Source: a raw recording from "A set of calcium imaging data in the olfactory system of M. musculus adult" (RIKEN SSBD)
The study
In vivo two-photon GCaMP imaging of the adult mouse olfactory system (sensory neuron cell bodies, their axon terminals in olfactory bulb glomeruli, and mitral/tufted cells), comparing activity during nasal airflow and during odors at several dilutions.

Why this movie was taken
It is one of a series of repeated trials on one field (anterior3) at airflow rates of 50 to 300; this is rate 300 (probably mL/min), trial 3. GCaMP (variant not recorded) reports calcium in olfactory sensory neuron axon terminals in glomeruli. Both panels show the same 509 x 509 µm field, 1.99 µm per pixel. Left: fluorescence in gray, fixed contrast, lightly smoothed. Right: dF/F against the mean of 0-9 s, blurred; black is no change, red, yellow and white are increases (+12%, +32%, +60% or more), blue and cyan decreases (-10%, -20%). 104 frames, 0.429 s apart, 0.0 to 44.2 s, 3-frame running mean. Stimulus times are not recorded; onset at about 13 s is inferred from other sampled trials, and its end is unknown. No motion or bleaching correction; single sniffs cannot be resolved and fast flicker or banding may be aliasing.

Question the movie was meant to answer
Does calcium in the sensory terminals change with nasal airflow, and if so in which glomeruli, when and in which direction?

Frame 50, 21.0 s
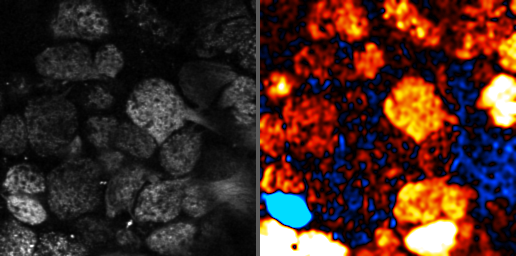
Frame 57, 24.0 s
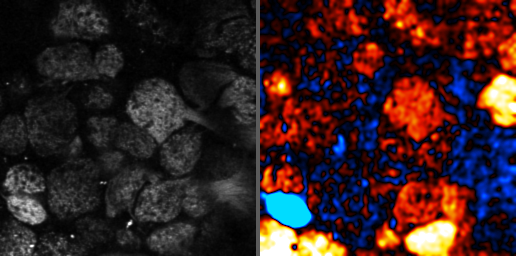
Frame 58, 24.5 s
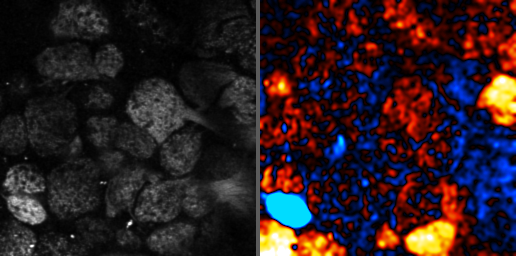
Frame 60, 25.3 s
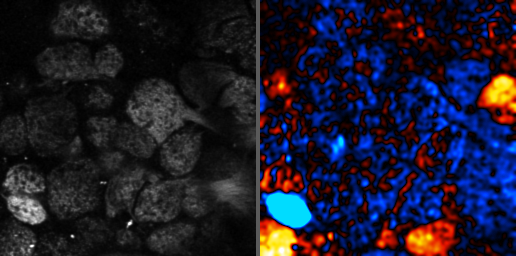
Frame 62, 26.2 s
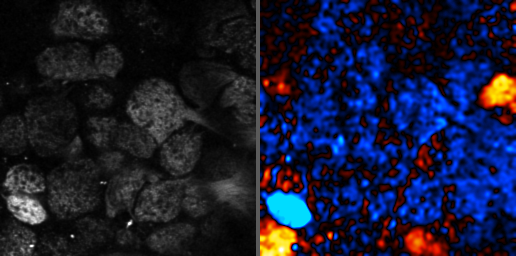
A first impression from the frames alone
One half of an apparently single territory holds calcium for about 20 s after airflow probably ends, up to a sharp internal border. Seen: both halves rise together to about +50-60%. From 24 s the half nearer the fascicles empties to about +4% by 26.2 s, while the other holds near +28% until about 34 s and is still +14-16% at 44.2 s. Inference: these are probably two abutting glomeruli with different receptors that share onset but not offset. Persistence far beyond clearance in neighbours implies continued firing, from odor retained in mucus, prolonged transduction or slow receptor deactivation. Pure mechanical drive should end with the flow, so this population hints at a chemical component or an unusual after-discharge.

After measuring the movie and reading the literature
One glomerulus stays active long after airflow
When air is blown through a mouse's nose, two neighbouring clusters of smell-nerve endings light up together, but when the flow seems to stop one goes dark within about 3 seconds while the other stays partly lit for at least 20 seconds, in all six trials examined from one imaged field.

Limits first. The end of airflow is inferred from neighbouring glomeruli; there is no flow or breathing trace, filtered-air control, odor panel or receptor label. Everything comes from one field, and one glomerulus cut by the image edge. What is seen is a tail; its cause is untested.

A patch of sensory terminals brightens as if it were one structure, but a dark gap crosses the resting image and the same line divides its later behaviour. Both lobes reach a dF/F of about 1.1. Near 24 s most excited neighbours switch off; the lower lobe is at 0.01 by 26-28 s, while the upper holds 0.52, then 0.50 at 30-34 s and 0.24 at 42-44 s.

The tail is present in 6 of 6 trials (four at rate 300, one at 200, one at 100). In each it exceeds every one of 732-786 brightness-matched placements of the same mask elsewhere in that movie. The border stays within about 1 px in 5 of 5 trials at 300 and 200.

Processing is an unlikely source. The display is a 3-frame running mean, which smears about 1 s, not 20 s. dF/F normalisation and black-level subtraction change the size but not the contrast between lobes; the gray panel shows the tail independently of the color panel. A simulated 0.7 px shift gives 0.025 or less, and a mask from another trial gives the same result. Axial movement is unmeasured, but in-plane neighbours return to zero.

The tail is probably more than slow calcium removal. Its slope just after the drop is shallower than later in 5 of 5 trials at 300 and 200, and double exponentials misfit in the same pattern. At rate 100 the signal falls, then rises by 0.152, which 0 of 786 matched placements do. Against this: no comparable rise occurs in the other 5 of 6 trials, two trials fit one exponential about as well at 31-33 s, and the rise is one trial. I put continued input at 75%.

Two glomeruli of different receptor identity is the natural reading, inferred. Shared onset holds only to about 0.4 s. Odorant trapped in still mucus, slow receptor shut-off or lost presynaptic inhibition could sustain the tail, and weak residual flow is not excluded. The reader's chemical component is plausible, not shown.

The nearest paper opened, PMC13116878, describes airflow responses that differ by glomerulus in amplitude. What remains is a glomerulus-specific tail of at least 20 s. The likely source, Iwata et al. 2017, could not be opened and may plot it. The decisive test is clean humidified air of varied duration with flow recorded and 90 s of imaging.

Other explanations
1. Flow or breathing continued after 24 s: under 10% as general flow, because the lower lobe and most excited regions measured fall by half at 24.0-24.9 s in the 300 trials. Weak residual flow or breathing that drives only this glomerulus: about 15%. It is not excluded; at rate 100 the signal is larger after the flow than late during it (0.29 against 0.18), which argues against a simple flow threshold.

2. Slow calcium buffering, store release or slow indicator in this glomerulus only: about 17%. The plateau in 5 of 5 and the rate-100 rise count against passive clearance; the two trials that fit one exponential count for it. Delayed store release could itself give a plateau.

3. Focus shift or drift: under 3%. A 0.7 px lateral shift gives 0.025 or less, and neighbours in plane return to zero. Axial shift cannot be measured without a stack.

4. Bleed-through from a structure off the right edge or out of plane: about 5%. Late and flow-response textures correlate 0.51-0.79 in the 300 and 200 trials. Against me: 0.01 in 100_3, where signals are weak.

5. One glomerulus divided by local presynaptic inhibition: about 7%.

6. Juxtaglomerular-cell signal, which can outlast a stimulus (PMC6175855): under 5%, since the record says OSN axons.

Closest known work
Nearest paper opened: PMC13116878 (passages). It reviews airflow responses in OSN axons of about 50% of glomeruli, with amplitude varying by glomerulus, hinting at receptor-specific mechanosensitivity. Same: airflow drive differs by glomerulus. Left as new: that neighbours can differ in what happens after airflow, with a tail of at least 20 s; the passages read do not mention this.

PMC6175855 (opened passages): interneuron calcium outlasts light stimulation by seconds; a few mitral cells do too. Same: after-activity. Differs: cell type, drive, duration.

PMC7073388 (opened passages): decay times alike in paired homologous glomeruli. Same: offset kinetics as a glomerular property. Differs: odor, same-receptor pairs, no tail.

PMC3027679 (opened passages): rat mitral/tufted cells paced by nasal airflow; no long tail in passages read.

PMC4585128 (opened passages): minutes-long habituation after odor, the opposite sign.

PMC3240484 (search abstract only): receptor-neuron bursts with glomerulus-specific durations, latencies; odor, 100-300 ms.

PMC5960692 (search abstract only): odor-specific post-stimulus calcium in Drosophila receptor axons; fly, odor.

PMC9354957 and PMC9352350 (opened passages) and PMC6768483 (keyword probe, no match): nothing on tails in what I read.

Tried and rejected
Single exponential tail: fits gave 22-52 s in the 300/200 trials, no meaningful value at rate 100; acceptable at 31-33 s in 300_4 and 200_2, too low in the other three. Earlier coarse-tile null for the rate-100 rise put it about 2 SD out, with at least two of 121 tiles as large; tiles included dim regions, and the brightness-matched null replaced it: 0 of 786. 'Loses half its signal': narrowed, the loss by 26.8-28 s is 0.58, 0.43, 0.51, 0.41 (300_1-4), 0.44 (200_2), 0.33 (100_3; only 0.04 with the lower lobe subtracted), so an early loss with the neighbours holds in 5 of 6. Post-flow rise in the 300 and 200 trials: rejected. Lobe correlation as an identity test: not informative. Carry-over from a previous trial: pre-stimulus slopes in the upper lobe are like the rest of the field in 300_3, 300_4, 200_2 and 100_3; 300_1 (-2.6% per 10 s) differs slightly. Uniqueness: a bottom-left glomerulus also outlasts the flow but is at 0.02-0.08 by 42-44 s in the 300 trials.

